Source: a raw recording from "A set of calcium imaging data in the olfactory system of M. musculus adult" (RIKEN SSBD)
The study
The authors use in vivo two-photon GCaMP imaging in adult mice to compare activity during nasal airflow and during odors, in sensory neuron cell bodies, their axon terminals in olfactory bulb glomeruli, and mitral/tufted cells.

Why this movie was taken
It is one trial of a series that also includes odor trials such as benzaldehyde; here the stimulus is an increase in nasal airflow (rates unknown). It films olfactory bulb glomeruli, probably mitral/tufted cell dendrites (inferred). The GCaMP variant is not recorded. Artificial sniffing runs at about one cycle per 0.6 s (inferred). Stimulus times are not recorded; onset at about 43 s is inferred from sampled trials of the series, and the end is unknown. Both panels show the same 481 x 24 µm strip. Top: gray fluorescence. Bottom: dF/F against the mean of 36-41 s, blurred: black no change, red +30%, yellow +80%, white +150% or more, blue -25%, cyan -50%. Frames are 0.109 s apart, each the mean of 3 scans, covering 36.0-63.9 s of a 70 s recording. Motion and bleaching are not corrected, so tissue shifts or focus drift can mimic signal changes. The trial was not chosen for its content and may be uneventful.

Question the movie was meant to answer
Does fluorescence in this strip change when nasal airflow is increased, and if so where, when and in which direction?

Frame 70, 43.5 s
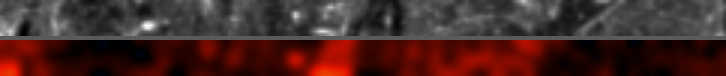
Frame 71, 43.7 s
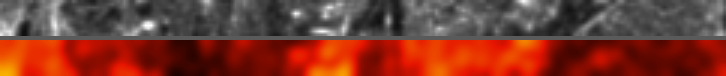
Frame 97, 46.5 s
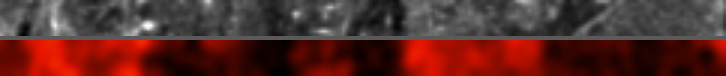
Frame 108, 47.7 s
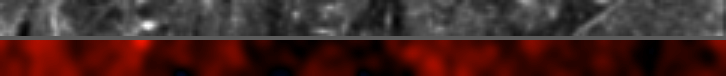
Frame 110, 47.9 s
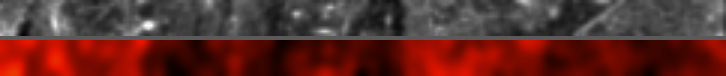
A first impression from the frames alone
The sustained response shrinks about tenfold while sniff pulses persist. Seen: both domains peak near +80% at 44.3-44.4 s, and their cycle averages fall to about +5 to +10% by 51-53 s. Pulses every 0.6 s stay at or slightly above their pre-stimulus size until 55.7 s. A common gain loss should shrink both components alike. Inference: sensory neurons may adapt to steady flow yet still answer pressure change at each inhalation, or inhibition may remove mainly the steady part. A decaying airflow step would look similar, and indicator nonlinearity near the peak could hide larger pulses there.

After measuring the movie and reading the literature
Airflow onset burst fades; sniff rhythm largely remains
In one recording, when airflow through a mouse's nose appeared to increase, two patches of its olfactory bulb flared and faded almost to their starting level within about eight seconds, while the small ripple with each artificial sniff shrank by only about a third and stayed somewhat above its starting size; the cause is untested.

What could not be tested comes first. There is no airflow trace, no second airflow trial, no sensory-axon recording and no indicator calibration, so the cause is open. A general link between ripple size and mean signal was tested and failed: a curve fitted here predicts the benzaldehyde trial in 2 of 5 domains.

Olfactory bulb glomeruli respond to airflow as well as odor, and under artificial sniffing their calcium signal ripples with each cycle. The first reader noted that the response to increased airflow faded about tenfold while the ripple persisted, and proposed separate handling of steady flow and pressure pulses.

The outline is seen in 2 of 2 named domains, in one trial. Both peak near +80% at 44.3-44.4 s and fall to +7-8% by 51-53 s. The 0.60 s ripple continues, and late in the stimulus it is 1.36 (left) and 1.50 (right) times its pre-stimulus size. In the other three domains measured it does not differ from pre-stimulus size.

Two corrections apply. The ripple roughly doubles at the peak, then shrinks to 0.63 and 0.71 of that. And the baseline is not a resting zero: after about 56 s the signal falls below it, with the ripple at 0.29 and 0.48 of its starting size. From that floor the response falls about threefold, not tenfold. Bleaching may contribute to the floor, but a linear drift correction leaves the ratio near 0.3.

In this trial the ripple changes less than proportionally with the mean. One adapting response with a compressive readout would suffice in the left and middle domains (about 40% overall). The right domain speaks against it: its ripple is nearly unrelated to its mean during the stimulus, and in the odor trial it shrinks to 0.62 with no change of mean. Two components (25%) and a decaying airflow step (25%) remain open. A change near 56 s suggests, but does not show, that flow stayed altered until then.

Averaging three scans lowers the ripple by 5% in every epoch. Motion, clipping, repeated frames and display do not explain the effect. The excerpt starts at 36 s, so earlier drift is unseen.

The nearest paper I opened, PMC8059884, describes tonic and inhalation-linked signals with adaptation for odors. What is left as new is the measurement for one airflow step. The probable source paper, Iwata et al. 2017, could not be read and may plot it. I score this as ordinary adaptation with a useful correction.

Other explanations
1. Two separable components (the first reader's idea). About 25%. For: R's nearly flat pulses in the stimulus, and a changing pulse-mean relation in R. Against: L and mid keep one relation across trials; R's odor-trial pulses are not preserved. The proposed pressure-pulse and inhibition mechanisms are untested.

2. Decaying airflow step. About 25%. Cannot be excluded: no flow trace. Against: a clear signal change near 56 s, at about the time odor-trial signals change (L and R at 55.7 s), and similar decaying transients in the odor trial.

3. Strictly proportional gain loss. Under 5%. Worst model in 3 of 3 domains tested, unless true zero lies well below the floor.

4. Indicator saturation hiding larger peak pulses. May form part of the compression; indicator and baseline unknown. Against a hard ceiling: mid reaches +270% gray in the odor trial, against +170% here. It cannot explain the fall of the mean.

5. Motion, focus, clipping, averaging, display. Under 5% for the main effect. Bleaching may lower the floor: weak strip -0.14, far -0.06, against -0.35 (L) and -0.27 (R) in gray units.

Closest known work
Nearest: PMC8059884 (passages opened). Glutamate signals on mitral/tufted tufts during repeated odor inhalations have tonic and inhalation-linked parts, with adapting, facilitating and suppressive courses that vary by glomerulus and concentration. Same: slow adaptation over seconds alongside inhalation coupling. Different: odor, glutamate sensor, no airflow step, no pulse-against-mean measure in the passages read. Left as new: only the numbers for an airflow step in one trial.

PMC8474650 (opened): mitral/tufted output adapts to repeated odor while sensory input stays relatively stable. Different: no airflow step or sniff-pulse separation in the passages read.

PMC4585128 (opened): glomerular odor habituation attributed to peripheral adaptation. Different: odor, no sniff component.

PMC3027679 (passages opened): rat; deodorized flow gives a respiratory pattern in some mitral/tufted cells, flow rate did not change the slow LFP, continuous flow gave no respiratory patterning. Different: electrophysiology, no step adaptation in the passages read.

PMC7378796 (opened): sniff-locked GCaMP in sensory neurons and mitral/tufted cells.

PMC13116878 (opened): cites Iwata 2017 for airflow responses in about 50% of glomeruli in sensory axons and 80% in mitral dendrites.

PMC12506969 (opened): airflow responses of bulb inhibitory neurons; no sniff-pulse analysis in the passages read.

PMC6597857 (opened): inhalation-linked dynamics, mostly odor; clean-air responses rare.

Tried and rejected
- Constant pulses: rejected in L and R.
- Proportional scaling: worst fit in 3 of 3 domains.
- One general pulse-mean curve: rejected; it cross-predicts the odor trial in 2 of 5 domains. My earlier 60% for a single compressive response was lowered to 40% for this reason.
- 'Roughly the square root of the mean': dropped. Exponents run 0.37-0.48 and fall to 0.19-0.38 with drift correction, or rise to 0.78 and 0.59 with a lower floor.
- Overlapping-window intervals of a check replaced for late/pre by non-overlapping ones; the others from a check remain too narrow.
- Rectified high-pass simulation: did not reproduce the data; few parameters tried.
- Odor-trial offset for R and mid was cut off in a check and was read in a check: R rises from 55.7 s; mid shows no sharp change.
- Display, motion, clipping, duplicates, scan averaging: too small.

